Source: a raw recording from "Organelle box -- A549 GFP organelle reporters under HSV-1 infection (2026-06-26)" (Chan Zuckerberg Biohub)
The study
Live A549 human lung adenocarcinoma cells, each well carrying one GFP-tagged organelle marker (NPM1, H2BC21, SLC3A2, ACTB, G3BP1 or CLTA), are left uninfected or infected with mCherry-tagged herpes simplex virus 1 at MOI 3 and imaged by spinning-disk confocal.

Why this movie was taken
It is one of 32 infected fields (wells B6, C6) filmed with the CLTA marker, alongside 9 uninfected fields (well A6). It was not chosen for what it shows and may be uneventful. Top left: GFP-CLTA, a marker for clathrin-coated vesicles, as a maximum projection that may not span the whole cell depth. Top right: label-free phase, reconstructed from brightfield, one plane. Bottom left: the virus's mCherry, a signal that fills infected cells, one plane. Bottom right: Hoechst (DNA), one plane. Seven frames, at 0, 3, 6, 9, 12, 15 and 18 h after virus was added; 0.352 µm per pixel. Cells can move, divide or detach unseen between frames. Fluorescence is shown at fixed contrast, gamma 0.7, and the brightest parts can saturate; bleaching, drift and focus are uncorrected. Fields of one well may overlap and are not independent replicates.

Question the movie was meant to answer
Do the clathrin marker, viral mCherry signal, cell shape and nuclear DNA stain change over 18 h after HSV-1 is added, and if so, when and in which cells?

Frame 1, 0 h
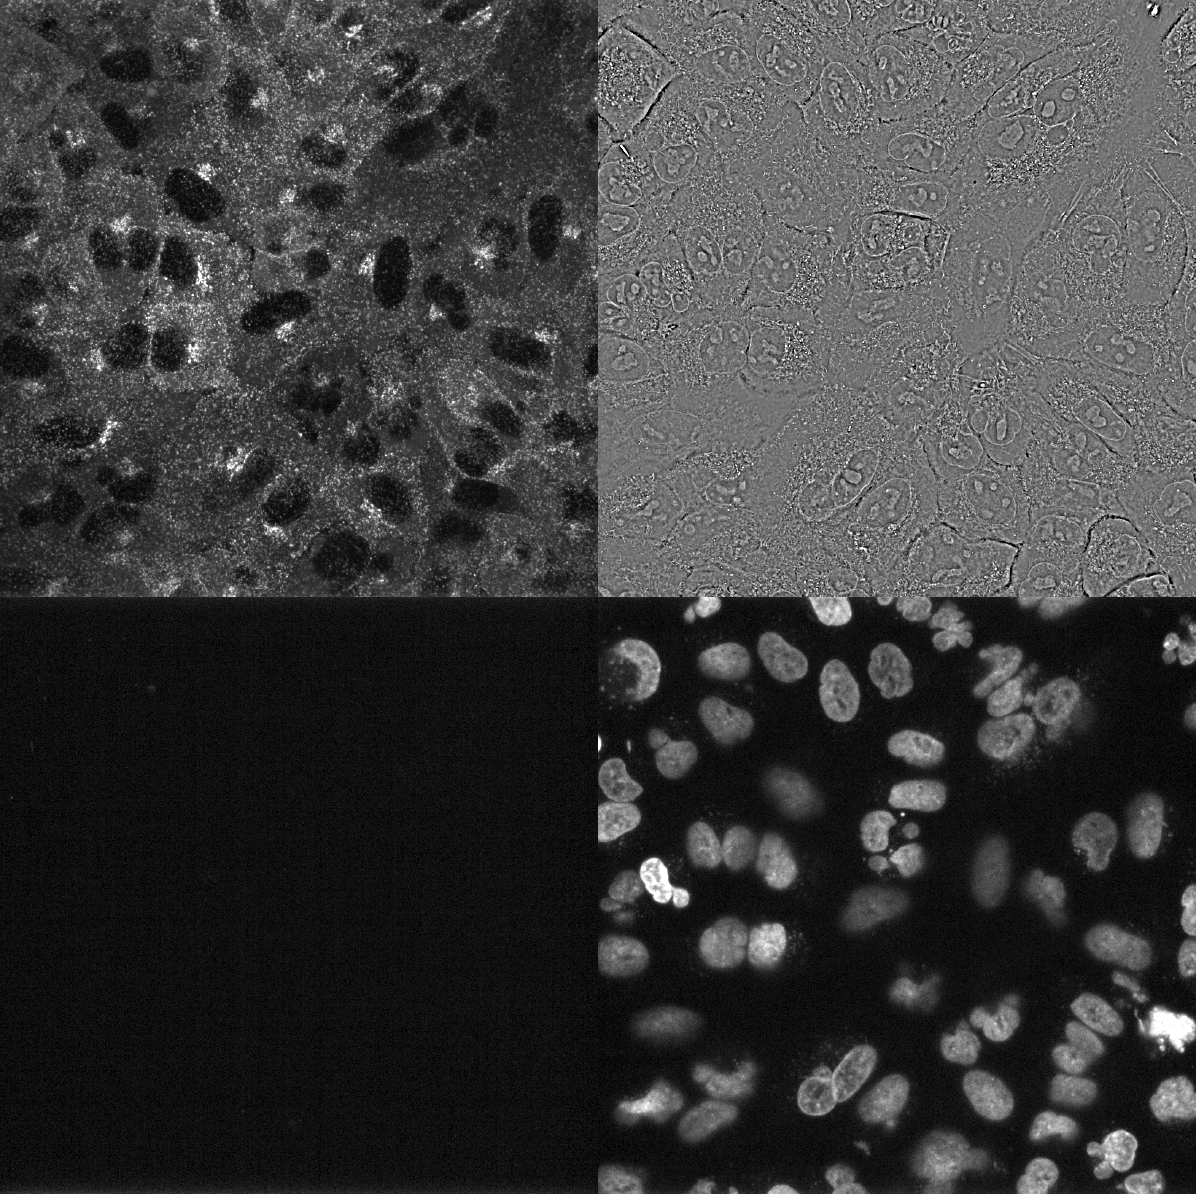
These A549 cells, a nearly confluent lung epithelial sheet, are running their normal membrane traffic. Clathrin light chain A coats vesicles that bud inward from the plasma membrane and others that leave the trans-Golgi network and endosomes. GFP-CLTA shows both likely pools: fine puncta scattered across each cell, and a dense cluster beside many nuclei, probably Golgi and recycling endosomes. The nuclei exclude the marker and appear as dark ovals, while dimmer haze between puncta probably includes unassembled clathrin.

HSV-1 has just been added. From other work, it delivers its DNA into the nucleus, takes over transcription, builds replication compartments there that push host chromatin aside, and later borrows Golgi and endosomal membranes to envelop new particles. Its mCherry should therefore report viral gene expression, and the clathrin pattern may reveal disturbed trafficking.

At this point no cell shows mCherry above background, as expected before viral proteins accumulate. Most cells are flat and spread, with distinct nucleoli and granular cytoplasm. The baseline is not uniform, though: many nuclei are lobed, indented or accompanied by small DNA bodies, and a few are very bright and compact, probably dying cells. Since these abnormalities precede any viral expression, similar shapes later cannot by themselves be blamed on infection.

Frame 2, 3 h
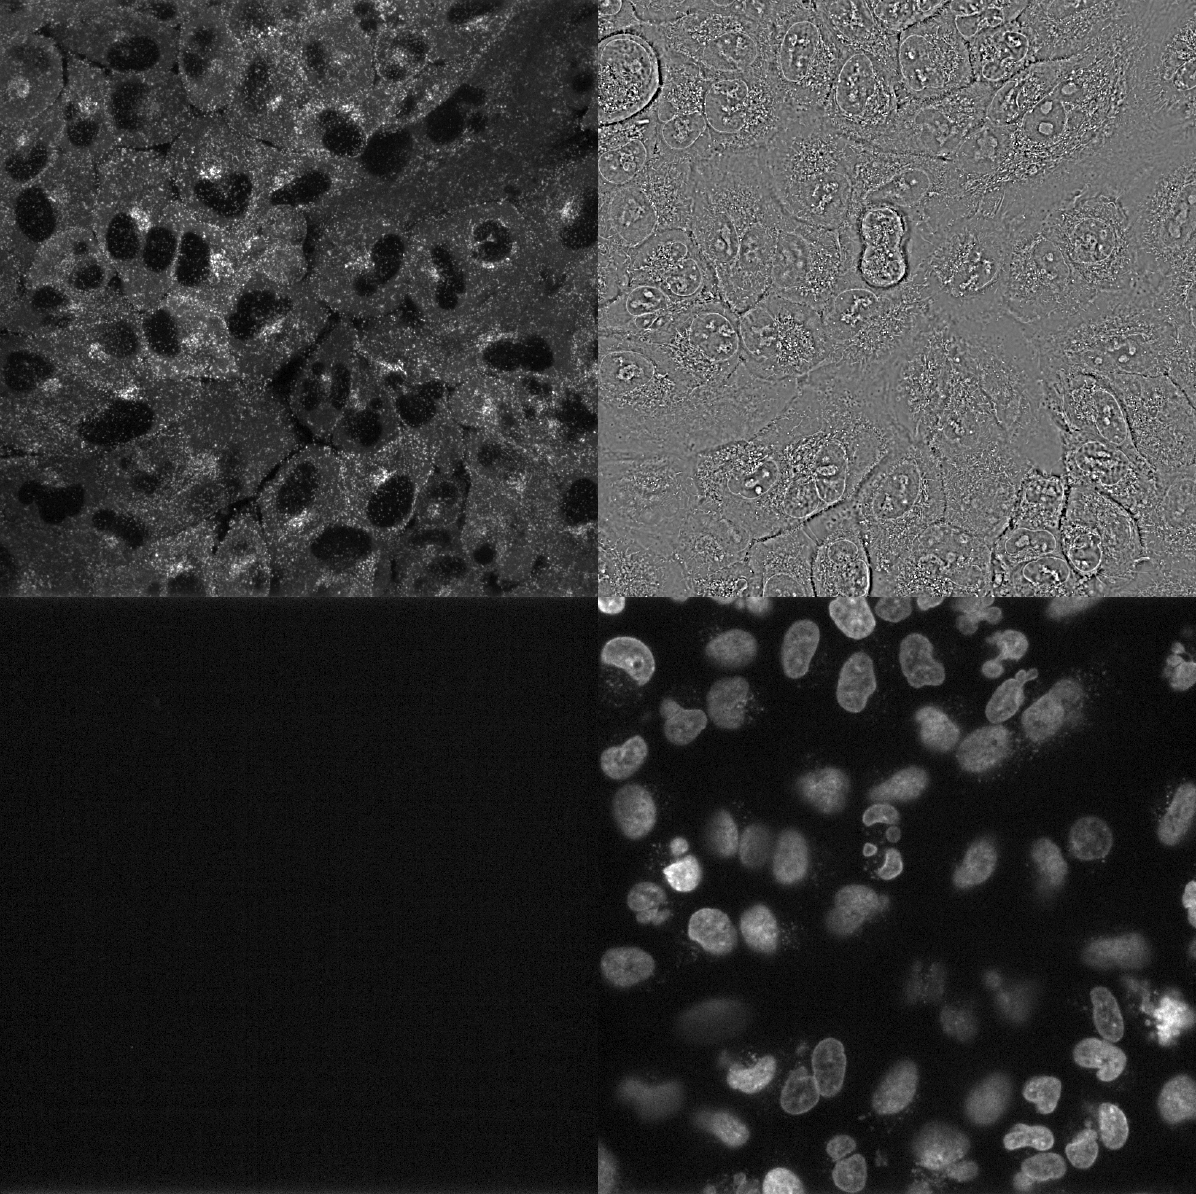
Viral expression is still undetectable at 3 h, with no cell showing mCherry above background. That does not mean the cells are uninfected: in other HSV-1 work, immediate-early transcription begins before a fluorescent reporter has been translated and matured enough to see.

The sheet itself has begun to loosen. Dark clefts now separate some neighbours in the GFP-CLTA view, and a few cells have pulled in. One cell that was angular has become rounded, and a compact two-lobed body stands where two nuclei with small DNA satellites lay in flatter cytoplasm. Its DNA forms crescents and fragments rather than aligned chromosomes, so dying or abnormally contracted cells fit better than ordinary mitosis, though an abnormal division remains possible. Since lobed nuclei preceded infection, this may be unrelated to virus.

Clathrin traffic looks largely intact: puncta remain scattered and juxtanuclear clusters persist. Nuclei have shifted position, but none shows convincing chromatin displacement by replication compartments; the dimmer ones may simply lie out of focus.

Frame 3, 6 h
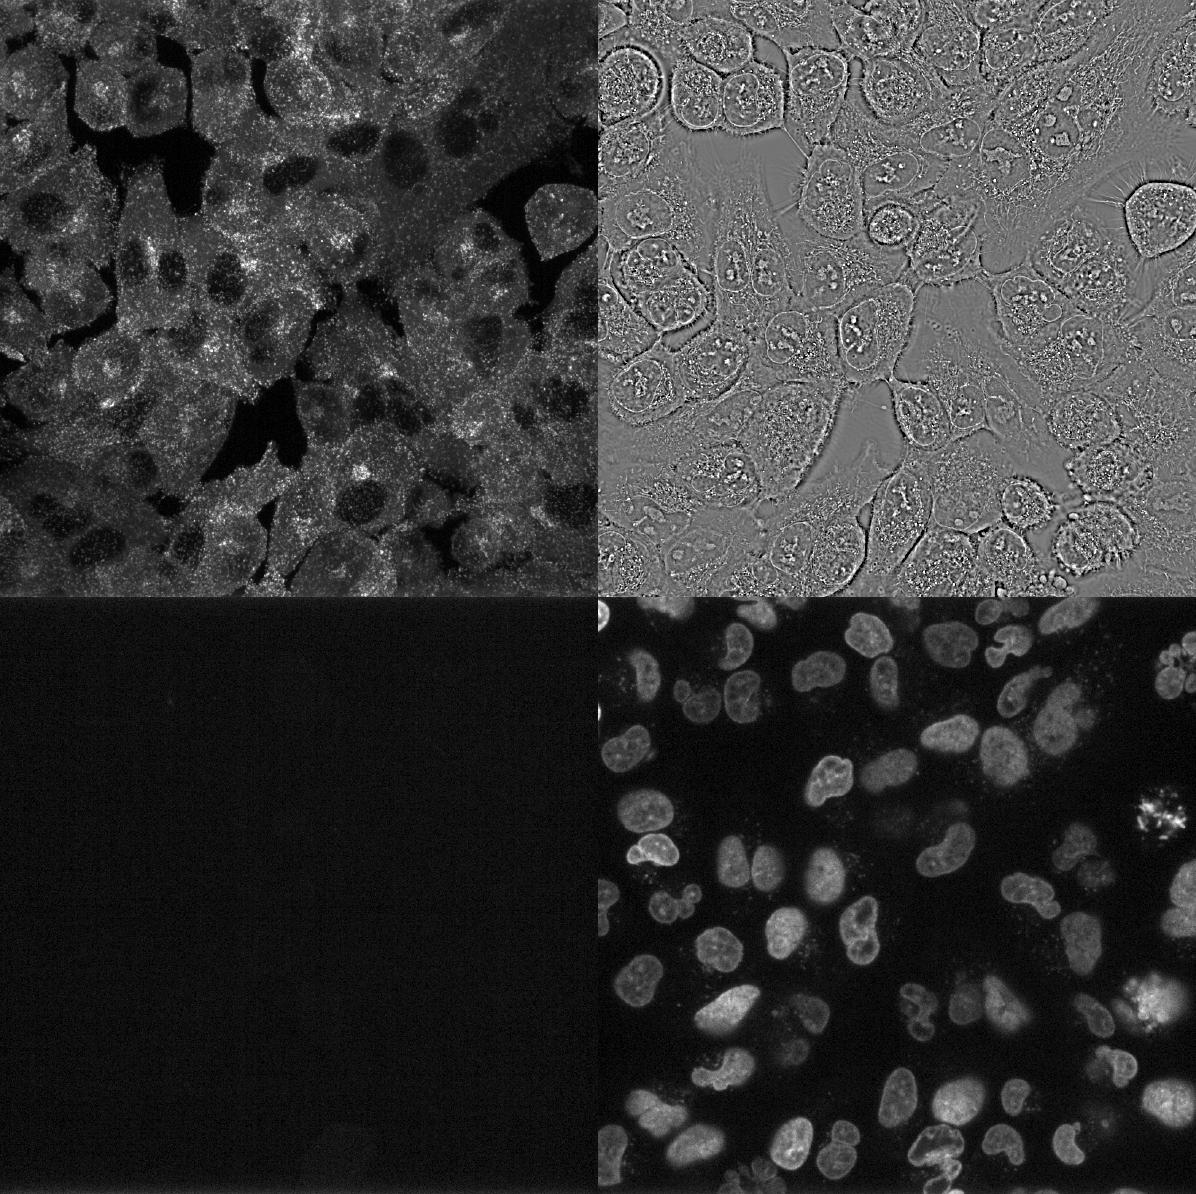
HSV-1 gene expression is just becoming visible in a few cells while the epithelial sheet begins to pull apart. One cell at the lower edge carries faint but even mCherry, and two or three others, including a small round cell near the centre, are barely above background. The lower-edge cell's nucleus has a bright DNA rim around dark interior spaces, as does a bilobed central nucleus, so early replication compartments are likely there, though folds remain possible.

The clefts of 3 h have widened into cell-free gaps covering about 8% of the field, and many cells have thicker, rounder edges, some tethered by retraction fibres. Uninfected fields close their gaps over this interval, which favours early cytopathic effect over imaging stress, although those cultures started sparser. Most contracting cells still lack detectable mCherry.

One rounded cell near the right edge is probably in early, perhaps abnormal, mitosis: its DNA has condensed into scattered clumps, and GFP-CLTA no longer outlines a nucleus.

Clathrin puncta persist, and compact juxtanuclear clusters are about as numerous as at 3 h, so Golgi and endosomes are not yet broadly dispersed; some look looser, but rounding stacks puncta over nuclei in the projection. The two-lobed body is gone. The small round cell lies where it stood, and its faint mCherry suggests a living infected cell rather than a dead remnant.

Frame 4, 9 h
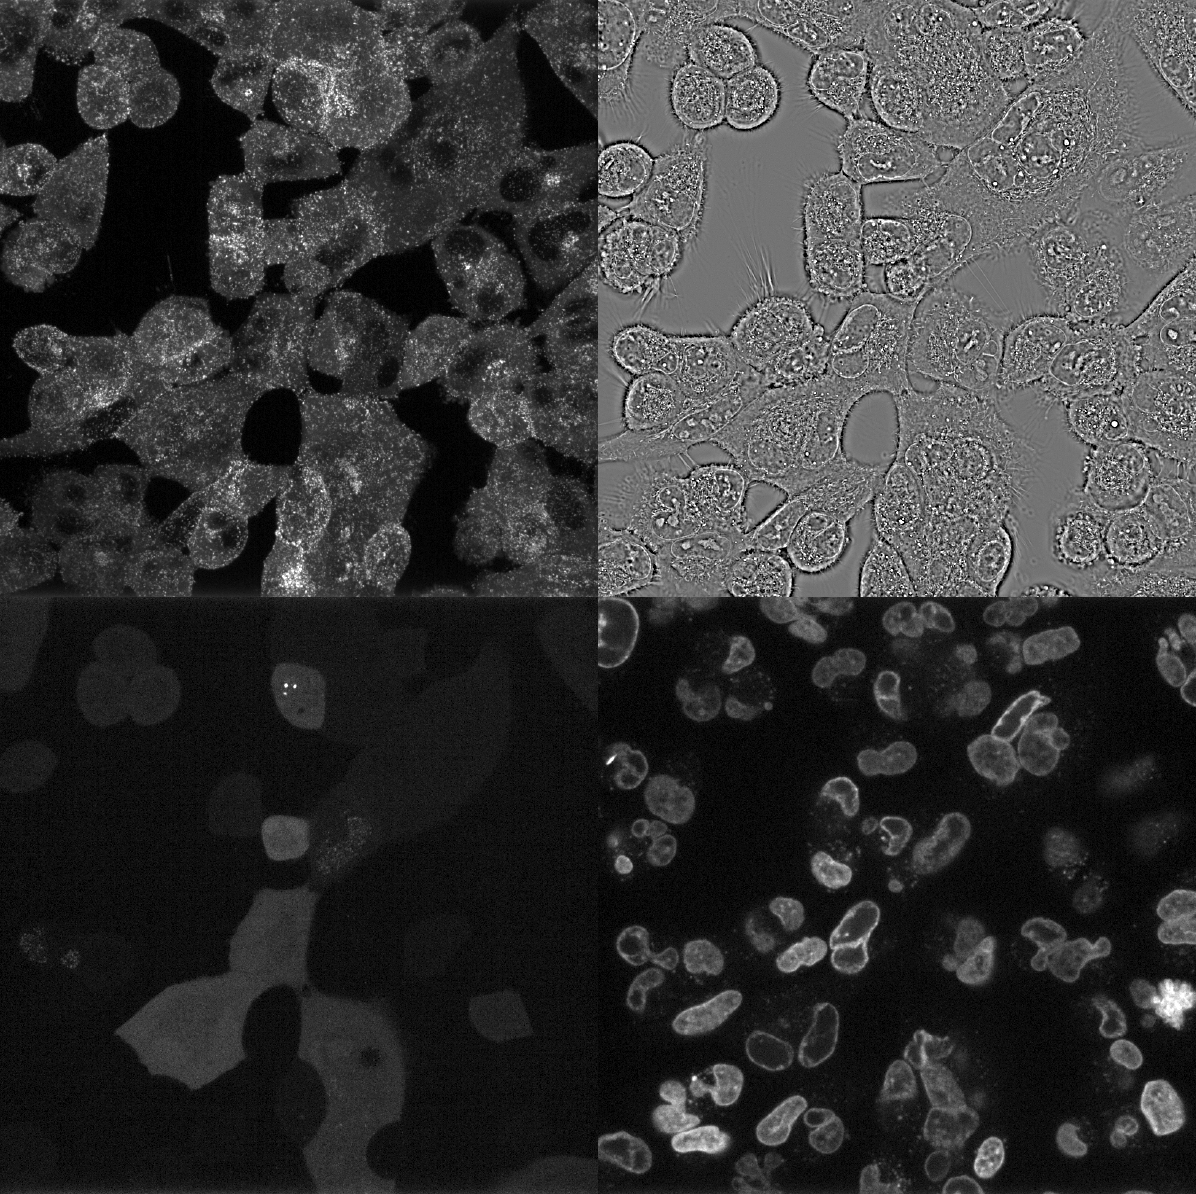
HSV-1 expression is now plain but uneven from cell to cell. mCherry is clearly raised in several cells around the central gap and a few others, and faint in many more, so cells probably differ in viral dose or speed of infection. The small round cell beside the centre, barely positive at 6 h, is probably the square cell that is now among the brightest.

Most of the brightest expressors have remodelled nuclei: the DNA stain is pushed into a thin rim or crescent around a hollow interior, as expected when replication compartments fill the nucleus and marginate host chromatin (PMC6832731). About a fifth of in-focus nuclei are hollow, against almost none at 6 h. The flat expressor below and right of the gap still has several filled nuclei, while some faint cells have hollow ones, so reporter level does not strictly track stage.

Contraction has accelerated: cell-free area has grown from about 8% to 22% of the field and the sheet is breaking into islands. Yet some strong expressors stay flat while a rounded trio is only faint, so rounding does not scale with mCherry.

Where the condensed-DNA cell stood at the right edge lie two flat, mCherry-negative cells, each with a nucleus and compact clathrin cluster, probably its daughters. Flat expressors have scattered puncta without a compact juxtanuclear cluster, possibly reflecting Golgi and endosome dispersal.

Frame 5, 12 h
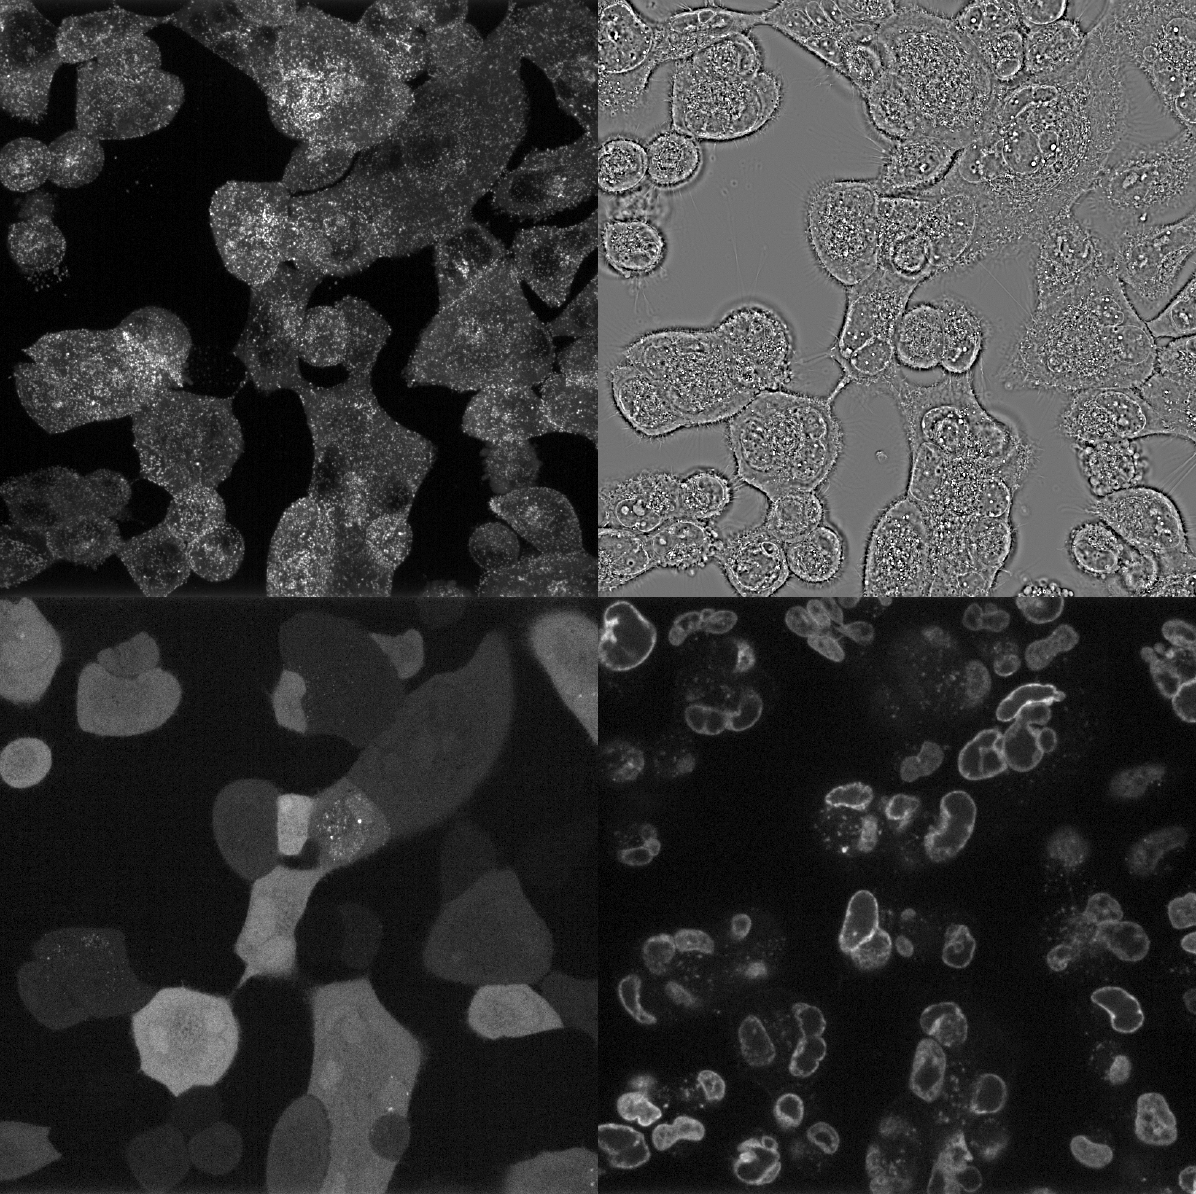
HSV-1 expression has intensified and spread: mCherry is up in nearly every cell that showed it at 9 h and is now visible in many that did not, so infection is staggered rather than failing in the dim cells. Chromatin margination follows. In the large, only moderately mCherry-positive cell beside the central group, nuclei that were filled at 9 h are now hollow with thin DNA rims, consistent with expanding replication compartments.

Infected neighbours now appear to be fusing. On the right, a faint cell and a negative one, separated by a sharp mCherry boundary at 9 h, are replaced by one large triangular body with even, still modest mCherry and several clustered nuclei. Two members of the rounded trio likewise form one smooth-edged body with nearly even mCherry and lobed, abutting nuclei, with a dimmer third cell still distinct. Loss of the mCherry boundary favours mixing of cytoplasm, though the moment of fusion was not seen and tight packing could look similar.

The flat strong expressor next to the central gap has contracted into a compact polygon, so flatness was only a delay.

Clathrin puncta remain abundant and scattered in strong expressors, while some dim rounded cells keep dense patches, so coat assembly probably continues despite reorganised membranes. A very bright compact DNA mass at the right edge, present since 0 h, is gone, its outcome unseen.

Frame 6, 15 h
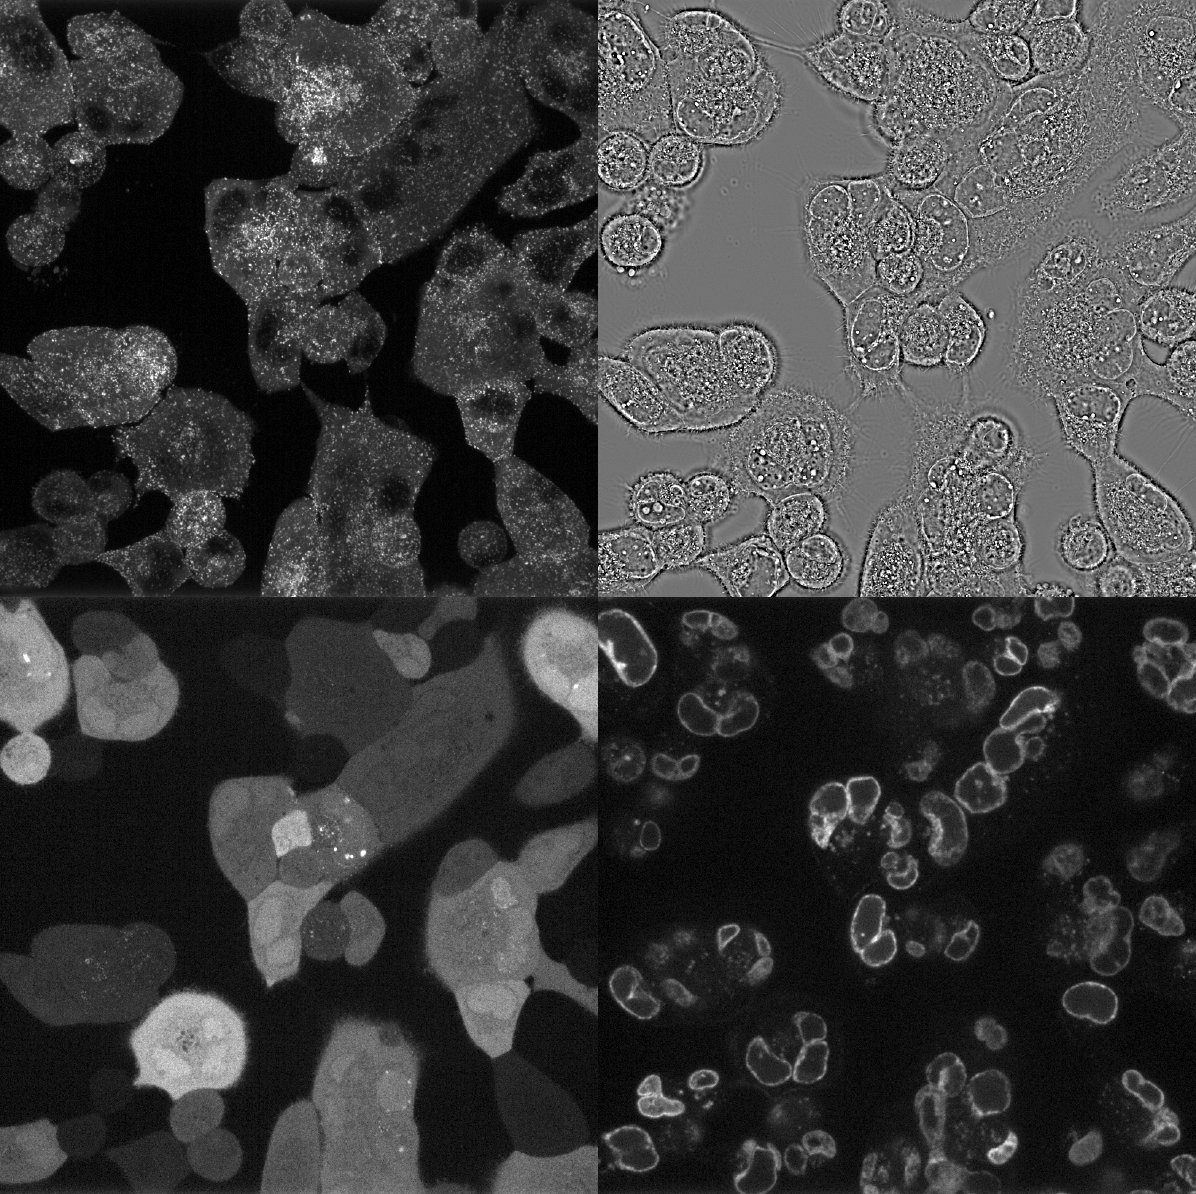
HSV-1 is moving into its late nuclear phase in more of the sheet. The large multinucleated body on the right, dim and triangular at 12 h, has about three times the mCherry, and the small rounded pair beside the central group has become clearly positive, supporting staggered infection. Roughly two in five in-focus nuclei are now hollow.

In the strongest expressor, all three nuclear profiles are now thin-rimmed hollows, consistent with growing replication compartments, although their combined area has grown only slightly. mCherry is about a tenth brighter inside them than in the surrounding cytoplasm, much as at 12 h. A soluble reporter excluded from cytoplasmic organelles could explain that, so it need not mean active nuclear import. Small vacuoles lie between the nuclei. This cell has spread again in phase, so its earlier contraction was reversible.

On the left, a rounded cell that lacked mCherry at 12 h now nearly matches the dim large cell it abuts, though phase still shows its outline; fusion is likely, with late onset of its own expression the alternative.

Contacts still fail elsewhere: the central group has pulled away from the strong expressors below, leaving thin strands. In one central cell, mCherry puncta have become fewer but brighter, perhaps viral protein assemblies or reporter in lysosomes.

Clathrin puncta persist, scattered in the strongest expressor but densely patched in some dimmer cells. Swollen nuclei elsewhere show as larger clathrin-free ovals.

